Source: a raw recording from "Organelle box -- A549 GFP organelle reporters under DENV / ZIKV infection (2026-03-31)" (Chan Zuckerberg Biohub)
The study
Live A549 human lung adenocarcinoma cells, each well carrying one GFP-tagged organelle marker (SEC61B, TOMM20, EEA1, PEX3, CLTA or RAB11A), were imaged in 3D every 6 h on a spinning-disk confocal. Conditions were two uninfected replicate wells, Dengue virus and Zika virus. With CLTA there are 9 Zika fields (well D5), 9 Dengue fields (C5) and 18 uninfected fields (A5, B5).

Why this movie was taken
It is one Zika field (well D5) of a collection recording organelles over time with and without infection; it was not chosen for what it shows and may be uneventful. Left: GFP-CLTA, a marker for clathrin-coated vesicles, as a maximum projection that may not span the cells' whole depth (gamma 0.7, reduced in size; brightest parts can saturate). Right: label-free phase, one plane, reconstructed from brightfield. Scale 0.352 µm per pixel, each panel about 210 µm wide. Four frames: 0, 6, 12 and 18 h after the first. Filming began a few hours after virus was added; exact delay and dose are not given. No channel reports which cells are infected. Cells can move, divide or detach unseen between frames. Bleaching, drift and focus are uncorrected. Fields of one well may overlap and are not independent replicates.

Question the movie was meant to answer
Do the GFP-CLTA pattern and the cells' shape, number or arrangement change over 18 h in a Zika-exposed well, and does any change differ from that in uninfected or Dengue wells?

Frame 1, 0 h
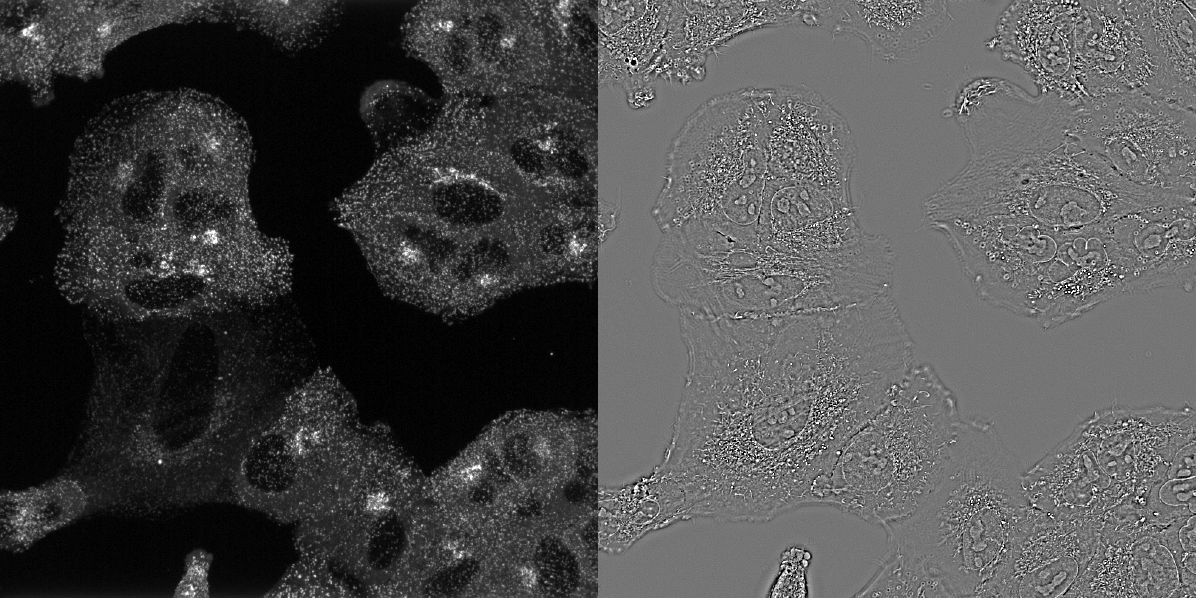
These A549 lung epithelial cells use clathrin to bud cargo vesicles from membranes, and GFP-CLTA reports the light chain of that coat. At the plasma membrane, coats gather receptors into pits that pinch inward; at the trans-Golgi network and endosomes, they help sort proteins such as lysosomal enzymes. Individual pits typically last about a minute in other cells, and flat plaques several minutes [PMC2731173], so 6 h sampling reveals their steady-state distribution rather than single uptake events. In other work, Zika often enters through clathrin-mediated endocytosis [PMC6500006], then replicates on ER membranes and leaves through the secretory pathway. The experiment asks whether that burden alters coat distribution or cell survival.

Now both clathrin pools look intact. Fine puncta cover the cells to their margins and overlie the dark nuclei, as expected for surface pits in a projection, while bright juxtanuclear clusters probably mark the trans-Golgi and nearby endosomes. One large, spread cell carries much less GFP-CLTA, yet phase shows clear nuclear outlines and abundant granules, so low tag expression is more likely than damage. Its nuclear region spans about 45 µm and looks like two overlapping nuclei or one deeply lobed nucleus, so the cell is probably binucleate or polyploid. The cells form spread islands separated by bare substrate, without widespread rounding or vacuolation. Infection may already be under way, but nothing here identifies infected cells.

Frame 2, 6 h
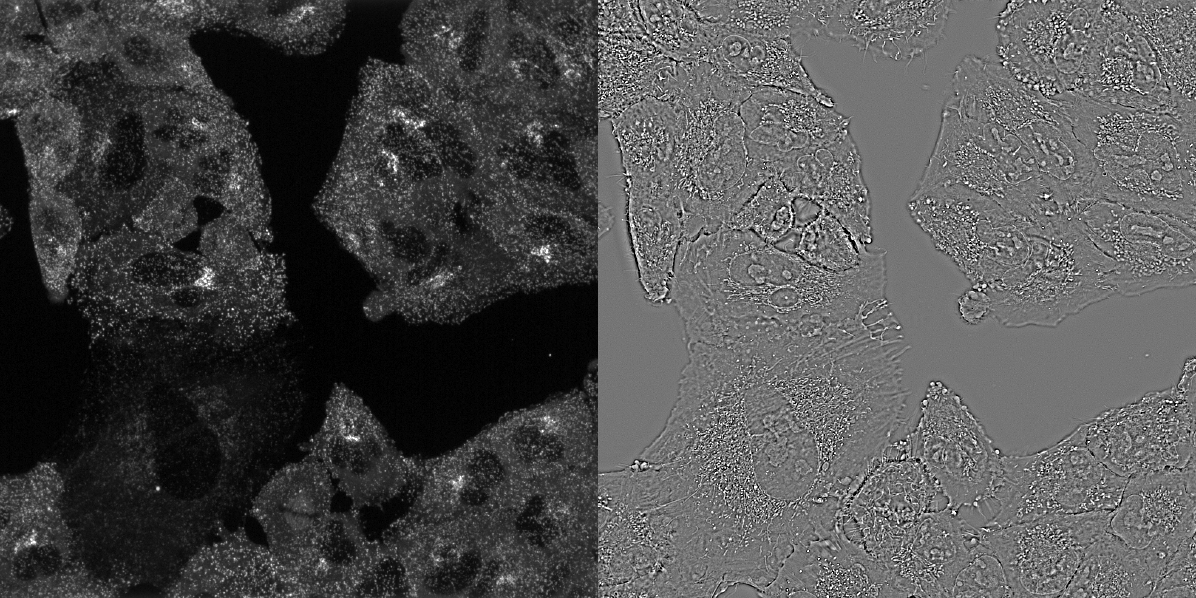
At least one cell is dividing, and it has put its clathrin to a different use. In a compact cell at the edge of the lower island, GFP-CLTA fills two lobes facing each other across a thin, dark bar about 14 µm long. The bar is probably the metaphase plate, whose chromosomes exclude the tag, and the lobes the two halves of the spindle. In other cells, mitotic clathrin binds spindle microtubules with TACC3 and ch-TOG and helps crosslink kinetochore fibres, while some remains in coated pits [PMC7875487]. This cell likewise keeps puncta near its margin. Small, compact cells in pairs along the upper-left island's flank and around a new gap within it may be recent daughters, though migration from neighbouring areas is possible.

The cells have also migrated and spread. The upper-left island has joined the cells above it, closing the bare strip between them, and the large low-CLTA cell has spread over formerly open substrate. Taut fibres along one side of that cell suggest its edge has pulled back there while still adhering. Its nuclear outlines and dense granules still support low tag expression rather than damage.

Elsewhere, surface puncta and juxtanuclear clusters persist, so coats are evidently still being assembled at both sites. The brightest clusters are about a fifth to a quarter dimmer while the typical cell signal is unchanged; cluster dispersal, cell thickness, focus or bleaching could each contribute. Phase shows no widespread rounding or vacuolation, so there is no clear Zika damage yet; early infection remains possible.

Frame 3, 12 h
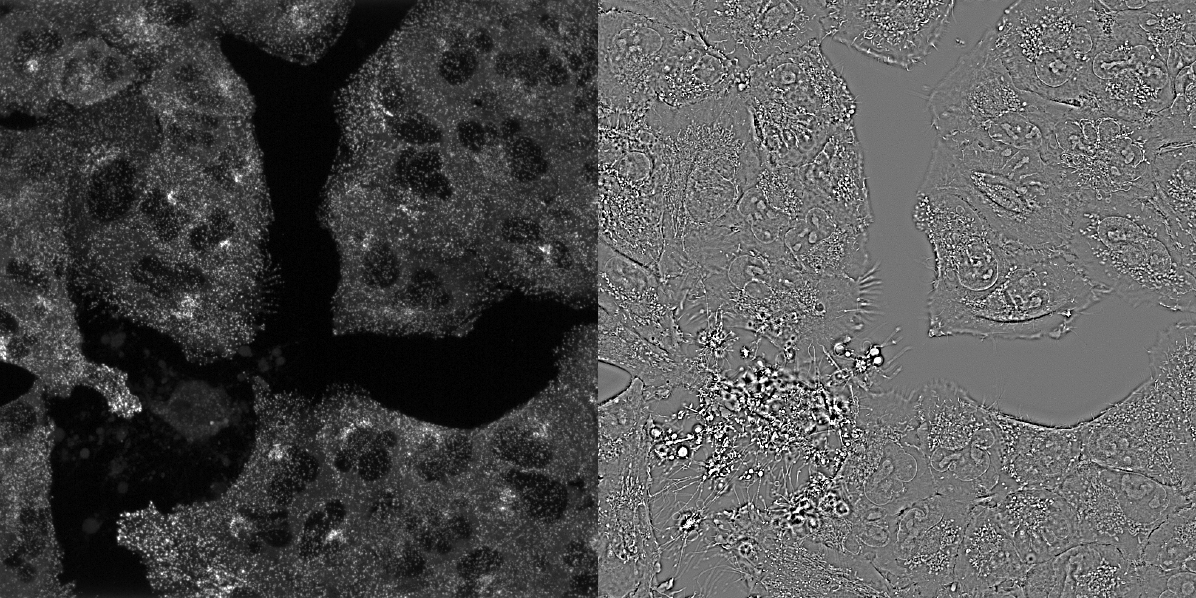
The large, low-CLTA cell has died within this 6 h interval. It has collapsed from a broad sheet into a shrunken remnant, surrounded in phase by blebs, round fragments and thin fibres still holding to the substrate. Its faint puncta have given way to a weak, diffuse glow in the remnant and fragments, so coated pits are probably no longer being assembled. Blebbing and fragmentation suggest apoptosis, possibly followed by membrane rupture, but no death marker confirms this. My earlier reading of low tag expression still fits, but the cell may already have been unhealthy.

Neighbours are moving into the vacated space: two send in protrusions densely studded with GFP-CLTA, about 1.5 and 2.3 times the typical cell signal, either from many coats or from local thickness. The gap in the island above has also closed, and the spindle seen at 6 h is no longer visible, so that cell has probably finished dividing. Elsewhere, cells remain spread and keep surface puncta, and the brightest juxtanuclear clusters hold roughly their 6 h level, so the death was not accompanied by a general loss of coats. Zika could have killed this cell, but one death could equally be background loss.

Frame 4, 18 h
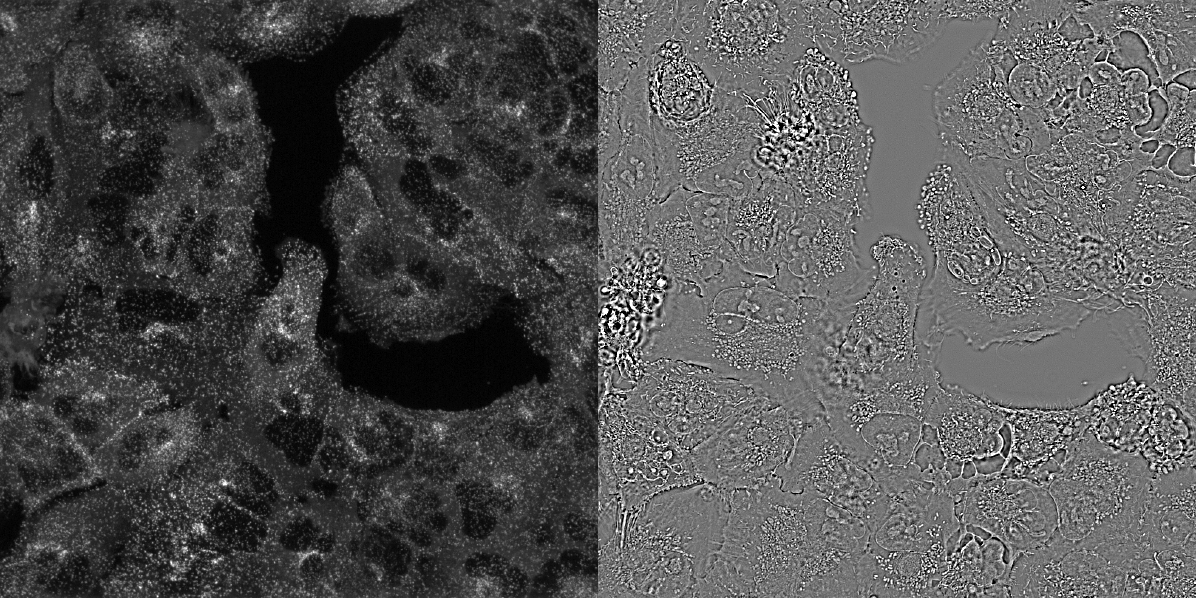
The surviving epithelium has closed over the dead cell's space within 6 h. Spread, nucleated cells now cover it, and another extends into the remaining channel. Most of the debris has gone, probably detached, displaced or engulfed, although a blurred clump still seems to lie over the covering cells. Those cells carry dispersed puncta and some juxtanuclear clusters, so coat assembly evidently continues. GFP-CLTA also lines some new cell contacts, perhaps because membranes there overlap or stand upright. The protrusions themselves have merged into the sheet, but near where the lower one advanced, puncta remain denser than average.

Stress or death now appears at several sites. Two granular, contracted bodies with trailing fibres, one at the left edge and one inside the upper-left island, show a diffuse GFP-CLTA glow with few puncta, like the earlier remnant. Both are probably dying cells. The island one lies where a ridged, intact cell sat 6 h earlier; the edge one could be displaced debris. Other cells have become coarse or clumped, but those beside the lower bay keep puncta and a juxtanuclear cluster, so they are stressed at most. Smooth-edged clefts or vacuoles appear near several cell borders. GFP-CLTA and puncta persist across them, well above bare substrate, so cell membrane still lies over or under them and they are not open holes. In other work, A549 cells given a high Zika dose begin to round at about 24 h [PMC9431523], so virus injury could explain this, but so could crowding or handling stress. No label here identifies infected cells, so the cause stays open.

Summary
A549 cells assemble clathrin coats at the plasma membrane for uptake, and at the trans-Golgi network and endosomes for sorting. GFP-CLTA showed both pools at 0 h, as surface puncta and bright juxtanuclear clusters, in cells forming spread islands. By 6 h the cells had migrated and spread, and one was caught in apparent metaphase with GFP-CLTA on its spindle.

Between 6 and 12 h, a large, low-CLTA cell died, leaving a shrunken remnant with diffuse signal, blebs and adherent fibres. Neighbours entered its space with CLTA-dense protrusions. By 18 h, spread cells had covered the site, and their puncta show that coats were still present.

The islands had largely merged by then, leaving a narrowed channel and bay. The brightest juxtanuclear clusters had dimmed mainly by 6 h. At 18 h, two more contracted bodies with diffuse GFP-CLTA, probably dying cells, had appeared, with coarse cells and smooth-edged clefts. Most cells stayed attached and kept their puncta.

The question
The movie answers this partly. Cell arrangement clearly changed: cells covered about 50% of the field at 0 h and 84% at 18 h, one cell died by 12 h, and its space was covered by 18 h. Cell number cannot be judged reliably because cells cross the field edges.

The two-pool CLTA pattern persisted. The brightest clusters lost about 28% of their signal over 18 h, but three uninfected fields lost 24–31%, so by this measure the dimming is not a Zika effect. A local-contrast measure fell somewhat more in the virus-exposed fields (30–41%) than in uninfected ones (14–25%), a hint that cell thickness or focus could also produce. Merging is not specific either, since uninfected cells also spread.

Stress is where the wells may differ. Coarse phase texture rose from about 15% to 39% of the cell area here, from 5% to 19% in a second Zika field and from 6% to 21% in a Dengue field, but stayed at 6–11% in the three uninfected fields, where no blebbing remnant or similar cleft was evident. This fits virus-associated stress shared by both viruses rather than a Zika-specific change. Only six fields were compared, with one well per virus and infected cells unmarked, so a well effect is not excluded.

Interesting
1. The cell that died was unusually large, with low GFP-CLTA and two overlapping nuclei or one deeply lobed nucleus about 45 µm long (0 and 6 h). It was probably binucleate or polyploid and may have been prone to death, with or without infection. Low-CLTA cells in an uninfected field survived 18 h, so low tag alone need not be harmful. A link between the cell's traits and its death is a guess. Track similar cells in all wells with DNA, caspase and Zika-antigen stains.

2. A cell at 6 h carried GFP-CLTA on both sides of an apparent metaphase plate. In other cells clathrin stabilises kinetochore fibres with TACC3 and ch-TOG [PMC7875487], so the tag probably reports this second role too, and at least one cell in the exposed well reached metaphase. Confidence is fairly high for the spindle; whether the cell was infected is unknown. Image every few minutes with a DNA dye, and compare mitotic timing between infected and uninfected cells.

3. Smooth-edged clefts or vacuoles appeared near cell borders at 18 h, mainly in crowded areas. GFP-CLTA continued across them, so they are not open holes. They could be trapped fluid, weakened junctions or virus-induced vacuoles; other work reports vacuolation in Zika-infected cells [PMC7508361]. Their presence is fairly certain, their nature is not. Test with extracellular dye, junction and viral-antigen stains, and density-matched uninfected wells.

